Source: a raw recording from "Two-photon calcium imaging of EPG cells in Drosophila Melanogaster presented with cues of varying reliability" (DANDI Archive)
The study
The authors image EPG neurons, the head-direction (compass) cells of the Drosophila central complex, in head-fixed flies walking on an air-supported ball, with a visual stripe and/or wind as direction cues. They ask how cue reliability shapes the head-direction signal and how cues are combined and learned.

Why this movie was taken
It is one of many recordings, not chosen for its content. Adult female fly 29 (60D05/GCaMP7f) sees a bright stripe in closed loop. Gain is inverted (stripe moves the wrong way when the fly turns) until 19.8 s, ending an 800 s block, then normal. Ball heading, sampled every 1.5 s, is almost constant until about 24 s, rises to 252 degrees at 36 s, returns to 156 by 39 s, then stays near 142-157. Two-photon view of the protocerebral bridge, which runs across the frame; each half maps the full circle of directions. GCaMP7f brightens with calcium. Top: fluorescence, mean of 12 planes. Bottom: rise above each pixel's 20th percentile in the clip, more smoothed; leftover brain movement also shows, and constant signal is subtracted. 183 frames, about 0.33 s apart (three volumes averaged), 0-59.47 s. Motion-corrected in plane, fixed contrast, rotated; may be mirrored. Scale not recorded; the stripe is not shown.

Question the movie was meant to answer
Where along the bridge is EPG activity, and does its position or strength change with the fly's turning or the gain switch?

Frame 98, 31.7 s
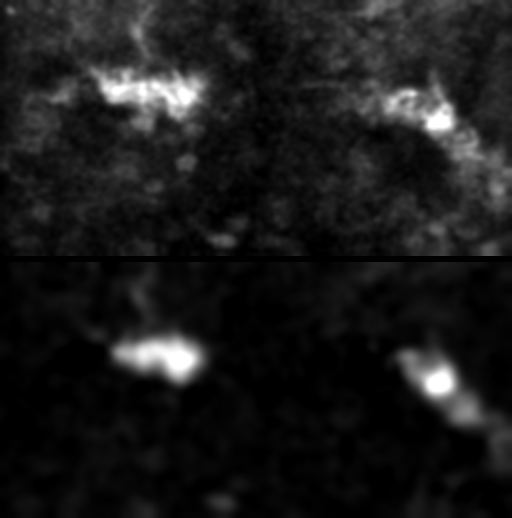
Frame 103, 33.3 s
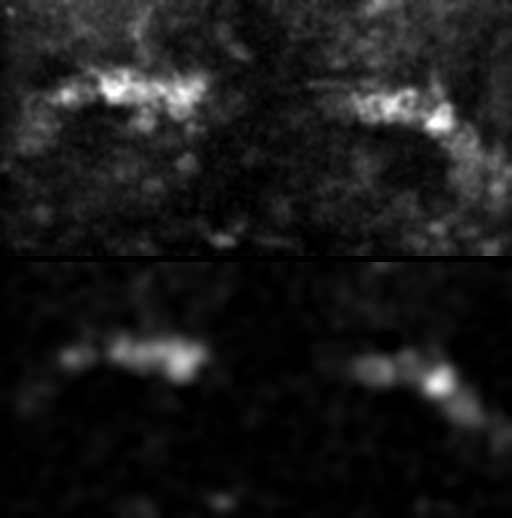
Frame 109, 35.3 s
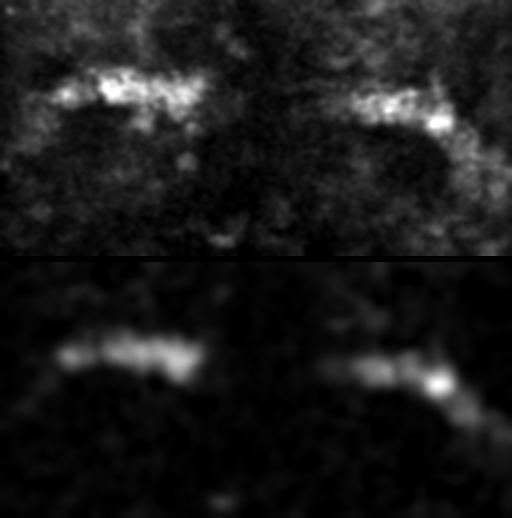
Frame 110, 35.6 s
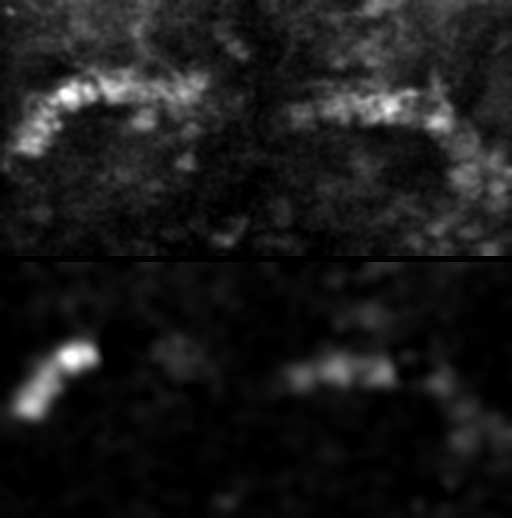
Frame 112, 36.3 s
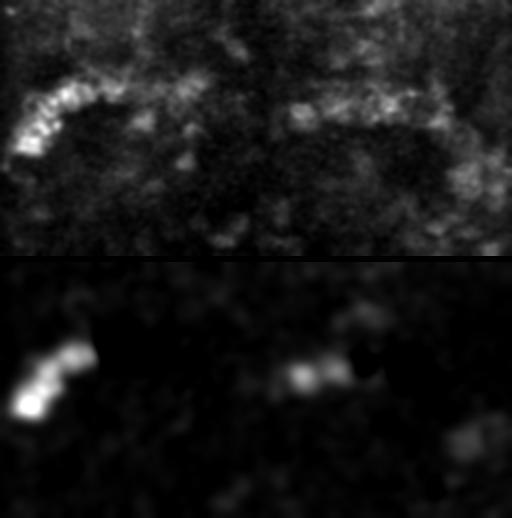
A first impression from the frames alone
Two candidate headings seem active together and flicker for about two seconds before the swing. Frames: at 33.3, 34.0 and 35.3 s a separate spot is lit outside the main block of the first half, with a dim gap between them. The second half shows a matching midline-side patch beside its old peak. The old peaks are dimmer than at 31.7 s. At 35.6 s the old group is gone and the new side dominates. Inference: the network may briefly hold two competing bumps, with the winner taking over, rather than sliding one bump. Caution: a glomerulus active in both epochs has a high 20th percentile, so baseline subtraction can create the gap, and averaging three volumes can mix moments.

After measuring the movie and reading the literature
Fly compass signal spreads before a sudden swing
In one fly, activity in the compass map spread sideways in flickers for about three seconds before it suddenly swung to a new direction; the place it first swung to stayed nearly dark, but the available tests cannot tell one smeared signal from two overlapping ones.

The test that would settle this, single-volume traces with a session-wide baseline and the stripe position, could not be run here. Two substitutes, one-versus-two-bump fits and a peak count, failed positive controls. I therefore cannot say whether this one event holds one heading or two.

EPG neurons write heading as one patch in each half of the protocerebral bridge. I straightened both halves, undid the display gamma and followed 13 glomerular segments. Something real happens: from frame 100 a segment on the leading flank, R35, rises from 0.14 (f98) to 0.75, sags to 0.36 at f107 and returns to 0.76 at f109; left L33 follows weakly, to 0.37. Noise is about 0.03. Vector strength falls to 0.36, from 0.59 just before, while mean activity stays high (0.47 against 0.45), so activity spreads.

The two-headed look is weaker than it appears. The left gap is a permanently dark line, with no normalised dip in 10 frames; the right dip exceeds 0.1 in 4 of 10 and vanishes as dF/F. The place that first takes over holds at most 0.09 of its range in 16 of 16 frames before f110. Frame 110 mixes old and new in one average of three volumes, so averaging or calcium decay suffices there.

Several results cut against a simple smeared bump. Fitted width and amplitude merely equal those at rest. One-bump fits are poorer at f103-105 and f109 (adjusted R2 0.77, 0.72) than at neighbouring frames (0.94). Mixtures of old and later-rest profiles fit well, though they also help ordinary frames, and a synthetic mixture yields two peaks on the right only, as seen.

Nor is this a regular prelude. Eight swings of 90 degrees or more occurred in three of five other movies; none of 48 preceding frames was two-peaked in both halves, spreading preceded only four of eight, and landing sites were at most 0.25 in seven of eight.

I prefer one bump spreading while it lags a turning fly (heading 114 to 252 degrees, 31.5 to 36 s), then catching up: about 0.5, against 0.25 for two components. Cause is untested. The source paper fits one bump per time point, and I found no text on two. The nearest paper opened, PMC5440168, already speculates that a degraded bump moves abnormally. What remains is one anecdotal flicker.

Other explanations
1) Two overlapping components, old heading plus one near the later resting place (about 0.25). FOR: old-plus-later mixtures raise R2 at f103 0.90 to 0.97, f104 0.92 to 0.98, f105 0.94 to 0.99, f109 0.88 to 0.99; R35/L33 is near where the bump rests at f136-183; a synthetic f98+f136 mix gives two peaks on the right only, as observed, so the missing left dip is not evidence against it. AGAINST: pairing helps other frames as much (f75 0.90 to 0.98, f86 0.84 to 0.96); R35 dims at f106-108; correlation of R35 with the main block is only -0.23 (f102-109) or +0.30 (f100-109); landing site not pre-lit. 

2) Display artefact alone (about 0.1): explains the left gap (dark line, 20th-percentile subtraction), not the rise of R35 and L33 in the top panel. 

3) Averaging three volumes or calcium decay: likely for f110. Cannot supply f103-109 from the landing state, absent until f110; alternation within 0.33 s between old and flank positions remains possible and untested (about 0.1). 

4) Brain movement (under 0.05): in-plane residual at most 0.3 px, background flat; axial movement not measured.

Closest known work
Nearest: PMC5440168 (opened): fly EPG/P-EN imaging; one bump per half-bridge; speculates that reduced bump amplitude lets activity elsewhere move the bump. Same: large bump movement tied to a degraded bump. Differs: P-EN silencing, speculation, no time course before a swing in the passages read. Left as new: one flickering flank episode, which is anecdotal. 
PMC10060160 (opened): mouse head-direction network gain predicts realignment speed; species differs, no two-peaked profile in passages read. 
PMC11365315 (opened): model, averaging for small and winner-take-all for large conflict; simulation. 
PMC12321575 (opened): source, see above. 
PMC12724720 (opened): no matching passage. 
PMC9584540 (not opened): multi-bump attractor theory. 
Seelig and Jayaraman 2015 and Kim et al. 2017, on cue-driven resets and bump uniqueness, are cited in PMC5440168 but were not opened.

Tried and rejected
One-versus-two von Mises fits: dBIC is about -6 in the window, but -24 in f80-88, which look single, and synthetic two-bump mixes give only +0.4 and -5.2; no power. 
Peak test in both halves: 0 of 7 frames f103-109 (right 3 of 7), but synthetic mixes gave right only (f98+f136) or none (f98+f113), so absence proves little. A looser peak count gave 16-87 percent of frames per half in the other movies, contaminated by wrap-around and dark gaps. 
Mixing old and landing frames: R2 0.33-0.67 for f103-109. 
f141-143 (about 46 s, after the swing) is the poorest one-bump profile I tested (adjusted R2 0.07-0.19); not pursued.

